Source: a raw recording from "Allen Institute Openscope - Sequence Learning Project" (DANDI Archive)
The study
Head-fixed mice on a running wheel passively watch three 2 s greyscale natural movie clips (A, B, C) while two-photon microscopy images four visual cortical areas at two depths each. Random-order sessions come before and after training sessions, in which A-B-C repeats for 50 min. The study asks whether cortical neurons come to predict a learned sequence, and whether this is common to several areas.

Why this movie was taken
It is one of many recordings, not chosen for what it shows. It is a training excerpt (repeats 154-164 of 500, 15 min in; two earlier training sessions) from an awake male, 102 days old, Cux2-CreERT2;Camk2a-tTA;Ai93, in primary visual cortex (V1), 265 µm deep. GCaMP6f in upper-layer excitatory neurons brightens when a cell fires. Left: fluorescence. Right: the same field as dF/F against each pixel's median in this clip, 0% black to +61% white; a cell active most of the time can look dark there. Flickering speckle is noise. Clips run back to back: A at 4.8 s, B at 6.8 s, C at 8.8 s, then every 6 s for each. Running speed is 0 throughout. Four raw frames are averaged per frame (about 0.42 s), smoothed and motion-corrected; 59.26 s, 1.2 µm pixels.

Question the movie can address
Which cells brighten, when, and is their activity related to the clips?

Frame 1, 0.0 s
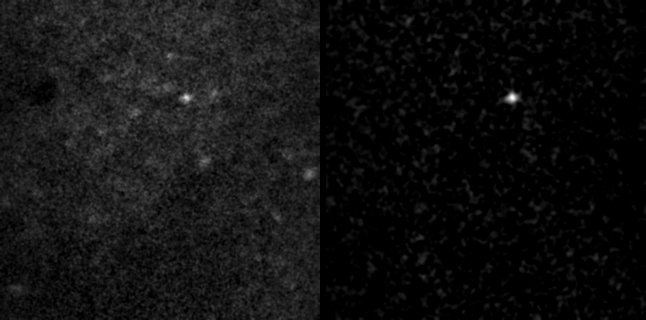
These are excitatory pyramidal neurons of the upper layers of V1, about 265 µm below the surface, in an awake mouse sitting still. They receive visual input relayed from the thalamus through layer 4, along with recurrent, inhibitory and higher-area input. When a cell spikes, calcium enters through voltage-gated channels and binds GCaMP6f; the fluorescence rises within tens to hundreds of milliseconds and decays more slowly, so each 0.42 s frame reports recent spiking rather than single spikes. In other V1 recordings, upper-layer firing is sparse, with each neuron driven by particular features at one place in the visual field. A cell tuned to part of a clip should therefore return at the same phase every 6 s, whereas internally driven firing need not. Prediction would be harder to show, since this order never varies.

The population is now mostly quiet, about 1.2 s into clip A. One neuron in the upper middle of the field is strongly active, standing far above its own median in dF/F. A few other bodies are visible in raw fluorescence but not in dF/F, so they sit near their usual level, through resting brightness or steady activity. The dark patch at one edge is probably a blood vessel. One event cannot yet be tied to clip A.

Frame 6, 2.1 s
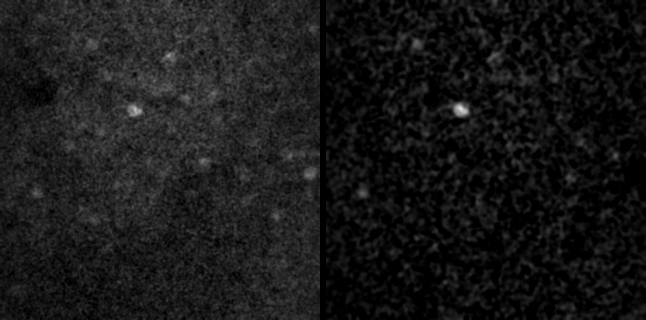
The active set has turned over completely: the first neuron's burst has ended and a different one is firing. The first cell's dF/F fell sharply within 0.4 s and merged with the noise by 0.8 s, which suits a short spike burst followed by calcium extrusion and unbinding from GCaMP6f. Another cell near the top edge was active only at 0.4 s, still in clip A.

Around the switch to clip B, at 0.8 s, no cell stands out, so this transition brings no obvious population onset response. By 1.7 s two cells at opposite sides of the field are weakly active, and the left one persists. At 2.1 s, about 1.3 s into B, a neuron left of the first fires strongly, having risen within a single frame.

Different features within the clips probably recruit different cells, but spontaneous firing would look the same. If locked to the clips, the first cell should return near 6 s and the new one near 8.1 s.

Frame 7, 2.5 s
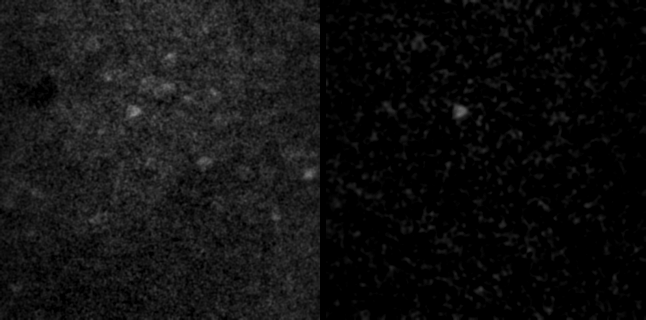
The neuron that fired at 2.1 s is winding down, and no other cell has taken over. Its dF/F has dropped to roughly half in one frame but stays clearly above the noise. In other cortical work, GCaMP6f signals from single spikes halve in roughly 0.15 s, so this remainder probably reflects spikes late in the previous frame, a larger calcium load, or a few further spikes now. Averaging over 0.42 s cannot separate these.

The weakly active cell on the left has also faded into the noise, so its response spanned only part of clip B. At about 1.7 s into B, the imaged population is almost silent, as expected for sparse upper-layer firing.

The dF/F background fell across the whole field. Lower activity in the surrounding neuropil could do this, but the firing cell's outline also changed, so a slight focus shift may contribute to both declines.

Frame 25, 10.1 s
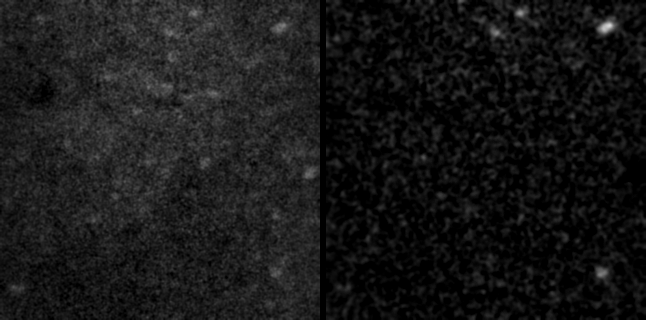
Four neurons are now firing together about 1.3 s into clip C, the most simultaneous activity so far. One near the upper right corner is strongest, with two weaker cells along the top edge and another at lower right. Shared excitatory drive from the clip could recruit them together, as could a spontaneous network event. A near-synchronous group in one frame cannot separate these; a return near 16.1 s would favour the clip.

The neuron that fired at 2.1 s, 1.3 s into B, has meanwhile returned: the same body rises at 8.0–8.4 s, 1.2–1.6 s into the next B, the first sign here of firing timed to a clip. An upper-middle neuron fires beside it and more strongly, reaching about 37% dF/F at 8.4 s; the same body had been weakly active at 4.6 s, 1.8 s into C. A third neuron, left of and below centre, fires at 9.2–9.7 s, early in C. The neuron active at 0.0 s did not return near 6.0 s, which weakens its link to A.

Otherwise firing stayed sparse, with weak single cells in A and two in B at 7.6 s, one of them a neighbour of today's brightest cell rather than the same cell. Background dF/F is raised now and was at 4.2 s, both in C, perhaps through neuropil activity, though focus drift remains possible.

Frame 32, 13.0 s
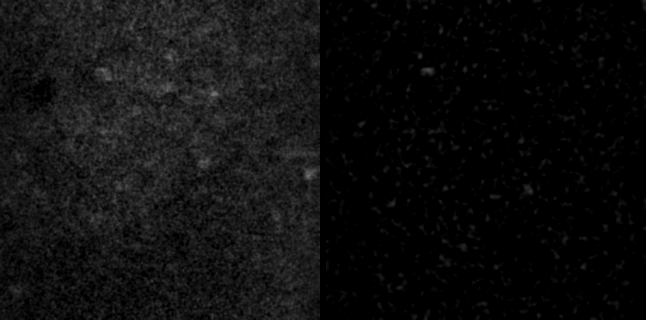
The active set turned over twice and the imaged population is now almost silent, about 0.2 s into clip B. The group from late in C did not keep firing: by 10.5 s the two top-edge cells were in the noise and the upper-right and lower-right cells were fading. Two other neurons had already risen strongly, the upper-middle cell last seen at 8.4 s and one below and right of centre, with the neuron that fired at 2.1 and 8.4 s weakly active too. The upper-middle cell was also active at this phase of C at 4.6 s, so it is a candidate for firing timed to the end of C. The two stronger cells remained visible but dimmer just after A began at 10.9 s, so that signal is probably calcium left from C rather than a response to A.

About 1.4 s into A, another neuron left of centre fired strongly, alongside a weaker cell farther right; both faded within a frame or two. The neuron active at 0.0 s was due near 12.0 s if locked to A, but stayed silent, as it did near 6.0 s. That weakens reliable locking for that cell, though cortical responses can fail on individual repeats.

One faint upper-left cell stayed weakly active from 11.8 s across the A–B switch. Background dF/F was already falling within C by 10.5 s, so its link to that clip is weaker.

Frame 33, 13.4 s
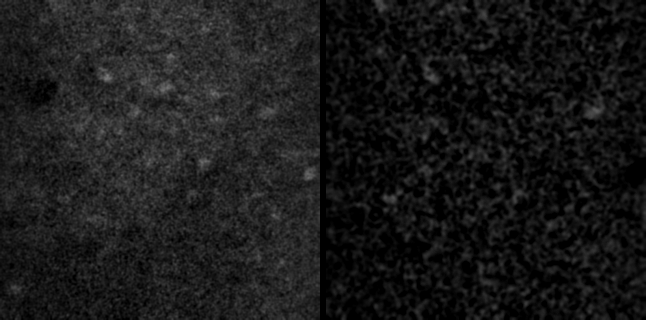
The imaged population stays nearly silent 0.6 s into clip B, but one neuron on the right, in the upper half of the field, has become weakly active. Its body rises in both raw fluorescence and dF/F within one frame, which suggests a few spikes. The right-hand cells active in earlier B clips, at 1.7 and 7.6 s, lay more than 50 µm away and are different neurons, so this is so far a single event. Activity in the same body near 19.4 s would favour B.

Background dF/F has also risen across the whole field, as it did midway through B at 2.1 s. Synchronous activity in surrounding axons and dendrites could do this, but several resting bodies changed in clarity without standing out in dF/F, so a small focus shift may contribute. The rise comes in B, which further weakens the earlier link to C. The resting-bright cell at the right edge brightens slightly too, but is far below its median and so stays dark in dF/F.

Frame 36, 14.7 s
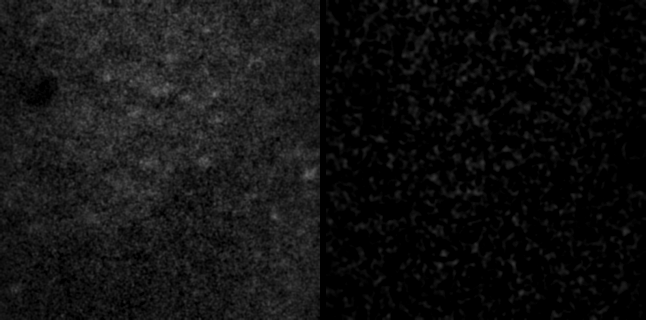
The imaged population has fallen silent at the end of clip B, with no cell body standing out in dF/F just before C begins. The right-hand neuron stayed active at 13.9 s, and its signal in the same body over two frames makes a real, weak spike response more likely than noise. It had faded into the background by 14.3 s, so its firing probably spanned only the middle of B.

A diffuse, elongated signal appeared in the upper middle at 13.9 s and weakened by 14.3 s, perhaps from a dendrite or out-of-focus cell. A neuron near the top edge was weakly active at 14.3 s but gone by 14.7 s.

Background dF/F remained raised through 14.3 s, then dropped across the field within one frame. It also fell late in B at 2.5 s, so neuropil activity may follow the clip, but two falls are weak evidence. Such whole-field changes are larger where the tissue is brighter, which argues against stray screen light, though focus shifts could contribute.

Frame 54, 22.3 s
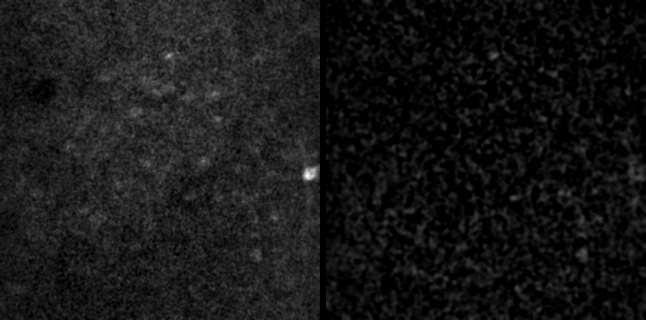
The most sustained change is in the resting-bright neuron at the right edge. Its raw fluorescence climbs in separate steps from 15.1 s, many of them 1.3–1.7 s apart, through C, A and B, and is highest now, 1.5 s into C. Calcium from single spikes would clear between these steps, so it is probably firing repeatedly, at changing phases of the clips. Its dF/F is only faintly raised, because it spends much of this recording similarly bright.

The rest of the population stayed sparse but repeated itself. The upper-middle neuron fired again at 16.4–16.8 s, as C gave way to A, close to its phase in the two previous C clips, and the same body is weakly active now. The group seen at 10.1 s did not return near 16.1 s; instead a different lower-right neuron fired strongly for one frame at 16.4 s, 1.6 s into C, and is weakly active again now, 1.5 s into C. Both are candidates for firing timed to late C. The neuron of 2.1 and 8.4 s was weakly active in A at 18.1 s, which loosens its link to B. The right-hand cell of 13.9 s was silent at the matching phase of B but weakly active at 21.9 s, 1.1 s into C.

Background dF/F is raised now but was low at 16.0 s, so it does not simply follow C.

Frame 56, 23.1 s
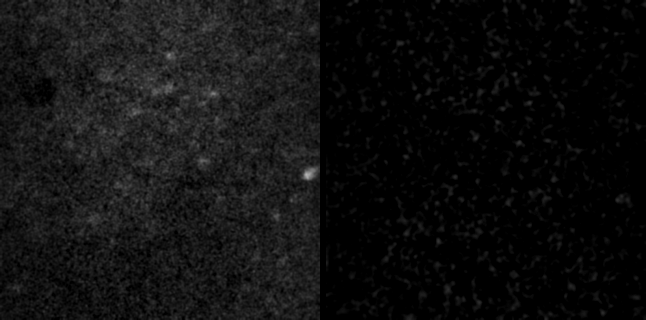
Late in clip C a small group of neurons fires briefly, and the population falls quiet again as A begins at 22.8 s. At 22.7 s, 1.9 s into C, the upper-middle cell rises well above its earlier weak level, joined by a weaker cell below and right of centre and a fainter one near the middle; the lower-right cell has already faded. By 23.1 s all three are in the noise, so they probably fired only a few spikes.

The timing is the most interesting part: the upper-middle body has now been active around the end of C in four consecutive cycles, at 4.6, 10.5, 16.8 and 22.7 s. It also fired strongly once outside that phase, late in B at 8.4 s, so it is not exclusive to C, but four in a row makes it the best candidate yet for a clip-locked response, testable near 28.6 s. In other work, V1 neurons answer natural movies with sparse, well-timed but unreliable spiking episodes (PMC8397750). The weaker cell lies about 36 µm from the one that accompanied it at 10.5 s, so the pair itself did not recur.

The right-edge neuron dims but stays bright. Background dF/F also falls across the field, so reduced neuropil activity or a focus shift may contribute.

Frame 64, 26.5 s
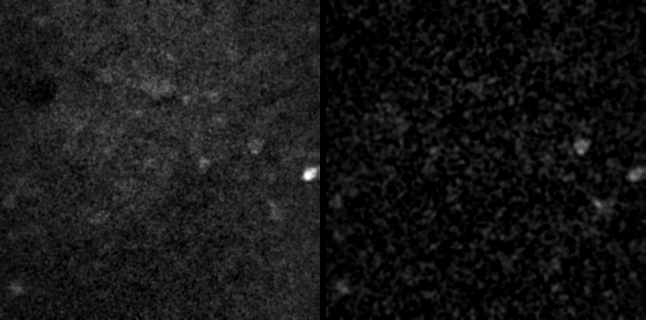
The right-edge neuron fires its strongest burst so far, beginning around the A–B switch. It is below its dF/F median at 24.4 s, rises sharply at 24.8 s and peaks at 25.2 s, when connected thin processes also light up. Most are probably dendrites in which back-propagating spikes opened calcium channels. They fade by 26.1 s while the soma stays raised, as expected if thin processes clear calcium faster, although a weak signal would also vanish into noise first. The same cell showed no rise at 13.4 s, which weakens locking to early B; 30.8–31.2 s is the next test.

A lower-left corner neuron and an upper-right neuron fired at 24.4 s, late in A. The upper-right signal collapsed within a frame, whereas the corner cell declined over 2 s, probably with further spikes. A right-hand cell, weak at 24.4 s, is active again 1.7 s into B, with a faint signal below it. Background dF/F has risen across the field, so neuropil activity or focus may add to these weak signals.

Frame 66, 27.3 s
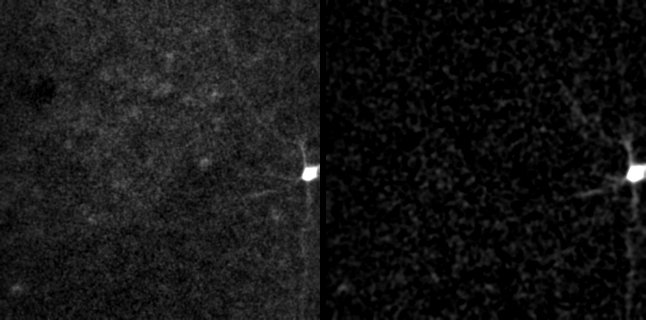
The right-edge neuron fires a second strong burst within about 2 s of the first, this time just after B gives way to C. Its soma was already moderately raised at 26.9 s, 0.1 s into C, then reached the top of the dF/F scale within one frame. Thin processes reappeared with it, consistent with spikes invading them again. Because the imaging plane runs roughly parallel to the cortical surface, these are probably basal dendrites; the long, straight one could be an axon.

Both bursts peak 0.4–0.5 s after a switch, so a scene-change response is possible, but the cell dimmed after the switch at 22.8 s. Intrinsic bursting is equally plausible. A burst near 29.2 s would favour switches, and one near 33.3 s would favour C.

This burst recruited no visible neighbours. The right-hand cell and the signal below it had faded by 26.9 s, when one neuron left of centre fired weakly for a single frame. Background dF/F also fell.

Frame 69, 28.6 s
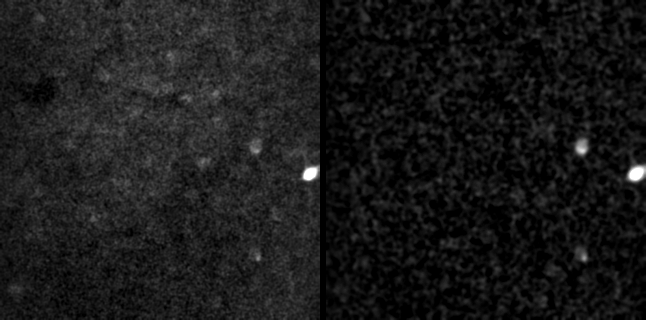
A small group of neurons becomes active late in clip C, but the expected upper-middle cell does not return. Its silence at 28.6 s, 1.8 s into C, ends its run of four cycles, so any locking is not fully reliable. A neuron right of centre rises from a faint signal at 28.2 s to about 34% dF/F now, so it has probably just fired several spikes. It is the same body that was active at 24.4 and 26.5 s, each time in the last half second of a clip, so it may follow something common to clip endings, or a rhythm near 2 s.

Two lower-right cells were active at 28.2 s; the lower one has faded, while the upper persists. They separate what looked like one candidate into two. The lower body fired at 10.1 s, 1.3 s into C, and the upper one at 16.4 and 22.3 s, 1.5–1.6 s into C. Three consecutive cycles make the upper cell a strong candidate for clip-locked firing; the next test is 34.2–34.6 s.

The right-edge neuron's processes mostly faded by 27.7 s, but its soma remains at the top of the dF/F scale. Slow somatic calcium clearance, continued spiking or both could sustain it; saturation hides any partial decline.

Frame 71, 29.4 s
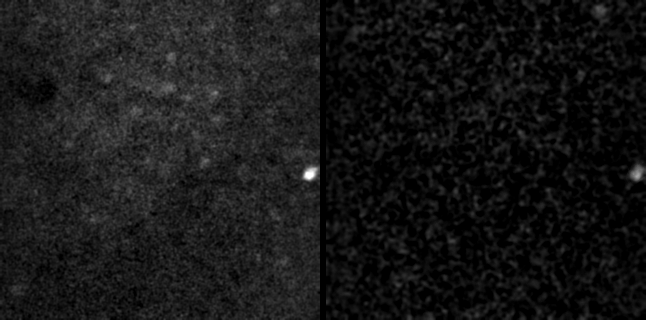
The right-edge neuron is winding down rather than bursting at the switch to clip A. Its soma leaves the top of the dF/F scale by 29.0 s and dims further by 29.4 s, 0.6 s into A. As at 22.8 s, this switch brought no rise, so a general scene-change response now looks unlikely; locking to C remains open until 33.3 s. The decline probably reflects less spiking, with calcium from the large burst still clearing. Its raw fluorescence stays bright because its usual level is high.

The right-of-centre and lower-right cells active late in C returned to the noise within one frame, so they probably fired only briefly, at the end of C. A cell near the bottom edge was faintly active at 29.0 s, and one near the upper right corner is weakly active now. Otherwise early A is nearly silent, as at 23.1 s. The upper-right cell could be driven by A, but one weak event cannot show that; 35.4 s is its next test.

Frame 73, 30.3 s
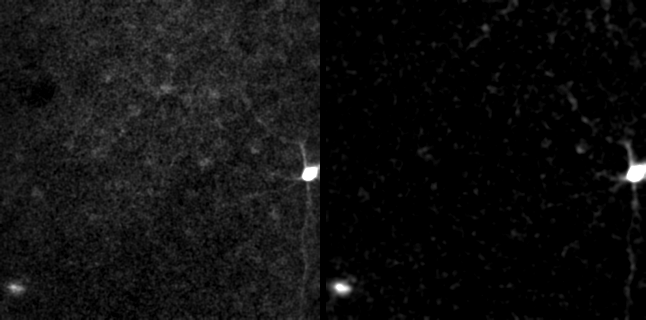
The lower-left corner neuron fires strongly again late in clip A, as it did one cycle ago. It is faint at 29.8 s and bright at 30.3 s, 1.5 s into A; its earlier response at 24.4 s came 1.6 s into A. Two matching cycles could still be chance: it was silent late in the earlier A clips, and its only earlier event, a weak one at 9.7 s, came in C. 36.4 s is the next test.

The right-edge neuron begins its third burst, rising slightly at 29.8 s, then saturating by 30.3 s as calcium signal fills its processes. This burst is mid-clip, and the cell was below its median at this phase one cycle ago, so intrinsic bursting or changing network drive fits better than locking. Because both cells were also active within about 0.4 s of each other near 24.4 s, a shared network event could explain both recurrences.

The weak neighbour left of the right-edge neuron is the right-of-centre cell of 28.6 s, active again for two frames. It has now been active late in four successive clips, A, B, C and A, so it follows no single clip. The upper-right cell has faded.

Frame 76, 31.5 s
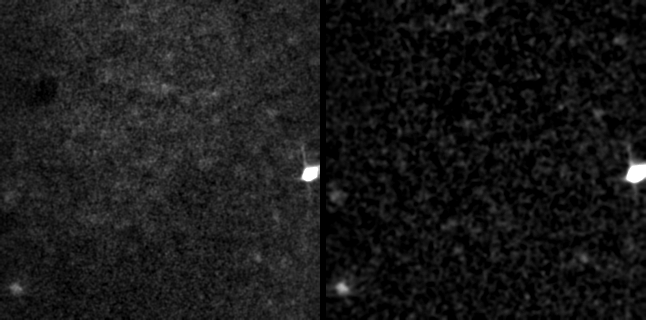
The right-edge neuron's third burst peaks at the very end of clip A and then subsides through the switch to B. At 30.7 s its processes fill further than at 30.3 s: an oblique branch extends away from the soma, and others fork beside it. This branching strengthens the reading of basal dendrites invaded by spikes. They dim by 31.1 s and have mostly vanished 0.7 s into B, with no second rise after the switch, so this cycle argues against a burst triggered by B onset. The soma remains saturated, so its own decline is hidden.

The lower-left corner neuron fades over about 1 s, slowly again, suggesting a few more spikes or a large calcium load. Its weak counterpart beside the right-edge neuron has gone.

At 31.5 s, faint bodies appear at the left edge and lower right, and the right-hand cell of 13.4–13.9 s is weakly active again, 0.7 s into B. Background dF/F rises across the field with them, as it did 0.6 s into B at 13.4 s, so neuropil activity or a focus shift may contribute. The lower-right body is the late-C candidate of 16.4 and 28.6 s, so its firing is not confined to C.

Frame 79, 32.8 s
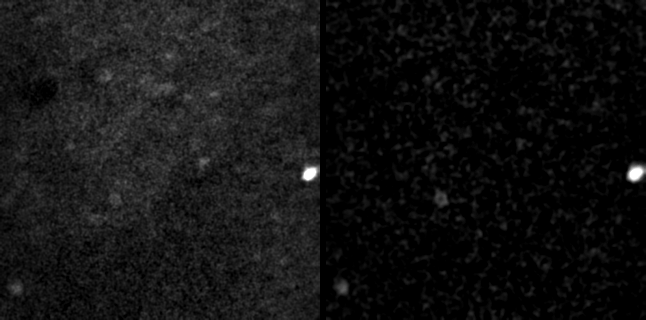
The right-edge neuron is clearing the calcium from its third burst, with no renewed firing visible through B. Its processes are gone by 31.9 s, and its saturated soma signal then shrinks frame by frame, revealing some of the decline that saturation had hidden. The lower-left corner neuron also keeps fading, still visible more than 2 s after its peak, so a few further spikes probably slow its decay.

Two weak cells matter more for timing. The right-hand neuron, faint earlier in B, is clearest at 32.4 s, 1.6 s into B, and gone by 32.8 s. It is the body that fired midway through B at 13.4–13.9 s, and not the right-of-centre cell of 26.5 s. It skipped the B clips between, so this is a second B response rather than a reliable one. As C begins, a ring-shaped neuron left of and below centre appears, probably because GCaMP6f is largely excluded from the nucleus. It is the cell that fired early in C at 9.2–9.7 s, silent in the three C clips between. 38.4 and 38.8 s are the next tests.

Background dF/F falls again around the end of B, modestly favouring a clip link, though focus could contribute.

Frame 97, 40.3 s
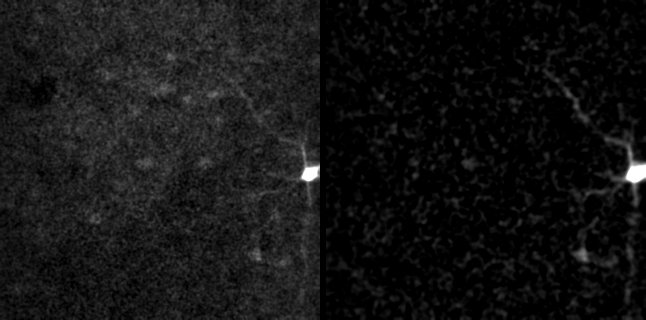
The right-edge neuron keeps firing, and then produces one of its most extensive bursts. Its signal falls to 34.0 s, 1.2 s into C, then returns to the top of the scale at 34.5 s with little process signal, before clearing by 36.6 s. A weaker rise follows at 37.0–37.4 s, early in B. After a return to its median at 38.7 s it rises at 39.1 s, 0.3 s into C, and saturates by 40.3 s. Calcium signal now extends into distant oblique and lateral branches, probably because repeated spikes invade more dendrite. It was fading, not bursting, at 33.3 s, so onsets 0.4 s into one C, 1.7 s into the next and 0.3 s into this one make reliable locking to C unlikely, and intrinsic bursting or varying network drive fits better.

The upper-middle neuron fires again at 34.5–34.9 s, from 1.7 s into C across the switch to A, after missing one cycle. That is its fifth response at this phase in six cycles. The lower-left corner neuron is silent late in A, which weakens its locking.

The right-hand cell is active again 1.4 s into B at 38.2 s. A lower-right neuron fires strongly at 39.9 s, and a second lower-right body, the late-C candidate of three earlier cycles, brightens 1.5 s into C, although a branch of the bursting neuron crosses close to it; 46.3 s is its next test.

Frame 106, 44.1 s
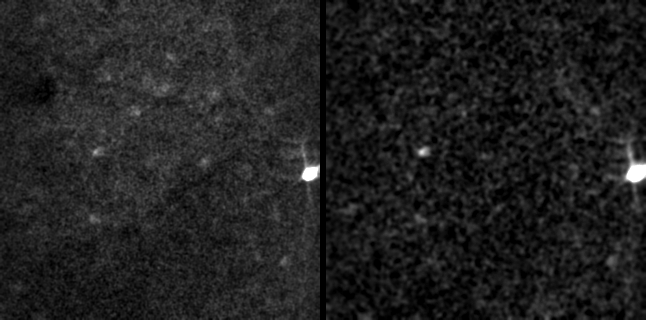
The right-edge neuron clears its large burst through clip A, then bursts again in B. Its processes fade by 41.2 s, while the soma declines slowly until 43.3 s, 0.5 s into B. By 43.7 s it saturates and its processes refill; they are already shrinking at 44.1 s. Similar moments in the two previous B clips showed no such burst, so intrinsic or varying network drive still fits better than clip locking.

The lower-right body fades with the branches but does not return with them, which modestly supports a separate cell. The upper-middle neuron stays silent at the end of C, and the lower-left corner neuron is again silent late in A, weakening the locking of both.

Other firing stays brief: a cell right of centre at the end of C, then one in the upper-left corner during A. The right-hand cell seen midway through B at 13.9, 32.4 and 38.2 s is active again at 43.7 s, 0.9 s into B, its fourth response in B. At 44.1 s, 1.3 s into B, a neuron left of centre rises sharply. The same body was weakly active 1.4 s into the previous B, at 38.2 s, but also in C at 39.5 s; 50.1 s is the test. The neuron that fired at this phase at 2.1 s is a different cell, about 70 µm away. Background dF/F rises again in B, to its highest level yet, perhaps through neuropil activity or focus.

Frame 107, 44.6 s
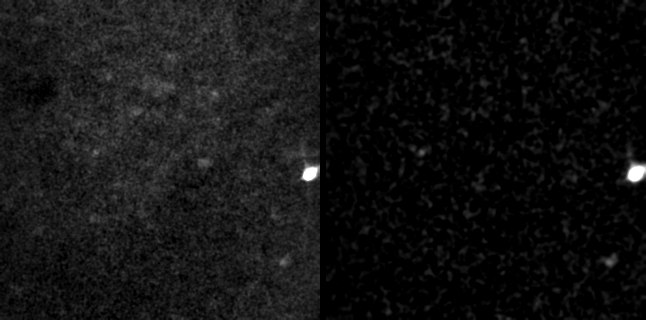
The population goes quiet near the end of clip B, while the right-edge neuron keeps a large calcium load in its soma. Its lateral and lower processes disappear within one frame and only a faint upper stub remains, so strong spiking has probably eased. The saturated soma hides its own decline.

The left-of-centre neuron drops from bright to barely detectable, suggesting a short burst with little firing afterward. By contrast, a small lower-right neuron, faint at 44.1 s, stands out more clearly now, 1.8 s into B, even as its surroundings dim. It probably fired a few more spikes, without following the right-edge cell's fading processes. It is the cell that fired at 39.9 s, 1.1 s into C, about 30 µm from the late-C candidate, so this neuron is active in both B and C.

Background dF/F falls across the field late in B, as at 2.5, 14.7 and 32.8 s. That recurrence strengthens a clip link. The change is larger where the tissue is brighter, which fits neuropil better than stray screen light, but focus is not excluded; 50.5 s is the next test.

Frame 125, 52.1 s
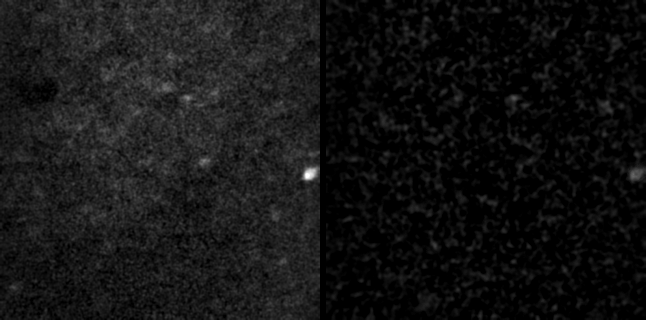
The right-edge neuron clears its large calcium load and then bursts again in B. Its soma, saturated at 44.6 s, is moderate by 45.8 s and gone from dF/F by 48.3 s. It rises from 48.8 s, as A gives way to B, saturates at 50.0 s, 1.2 s into B, when calcium signal again fills its upper, lower and oblique processes, and is faint by 52.1 s. The processes empty within one frame while the soma fades over about 2 s. It also rose in the previous two B clips, reviving a possible B preference, but onset and size vary and its bursts in A and C fit internal drive better.

Other cells fire briefly. The right-hand cell of mid-B returns at 45.8 s, but 1.0 s into C. A bottom-edge cell fires around the C–A switch near 47 s, near the phase at which one was active at 29.0 s, an upper-left cell at 48.8 s, and a cell just right of centre at 50.0–50.4 s. The neuron that opened the recording at 0.0 s, in A, fires again at 51.3–51.7 s, early in C, and is fading now, so it does not follow A. The left-of-centre neuron of 44.1 s fails its test near 50.1 s, and the upper-middle and lower-left corner neurons stay silent at their phases.

Background dF/F is low at 49.6 s but rises at 50.0 s and falls at 50.4 s, a small version of its earlier mid-B rise; it is raised again now in C.

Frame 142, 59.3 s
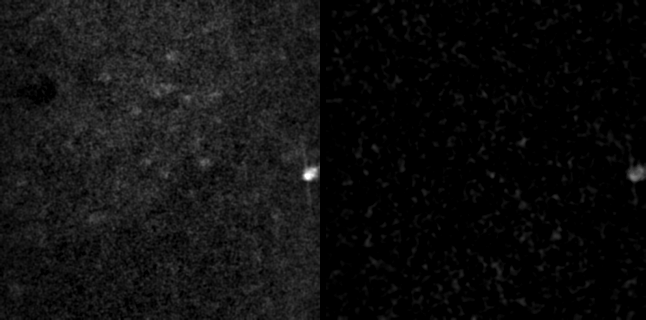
The right-edge neuron falls silent and then fires again, while the rest of the population stays sparse to the end. Its dF/F rises modestly at 53.4 s, 0.6 s into A, and is gone by 54.6 s. Its raw signal keeps dropping through B and most of C, as expected if firing nearly stopped and calcium cleared. It climbs again from 58.4 s, late in C, and peaks at 58.8 s with thin processes above and below the soma, suggesting renewed spikes invading its dendrites; by 59.3 s it is already slightly dimmer. The rise began before A, and its silence through B weakens the B preference, so intrinsic or network drive still fits best.

The neuron that opened the recording fires a third time at 58.4–58.8 s, at yet another phase. The right-of-centre cell is weakly active at 52.5 and 58.4 s, both 1.6–1.7 s into C, and the right-hand cell at 55.9 s, 1.1 s into B. A neuron at lower left fires at 56.3 s, and a round lower-right neuron at 56.7 s that is separate from the earlier lower-right cells. The upper-middle neuron misses the ends of both C clips.

Over all the repeats, several cells return at particular phases of the 6 s sequence more often than chance predicts. The upper-middle, upper lower-right, right-of-centre and right-hand cells show this best, yet none answers every repeat, and the right-edge neuron shows no such timing.

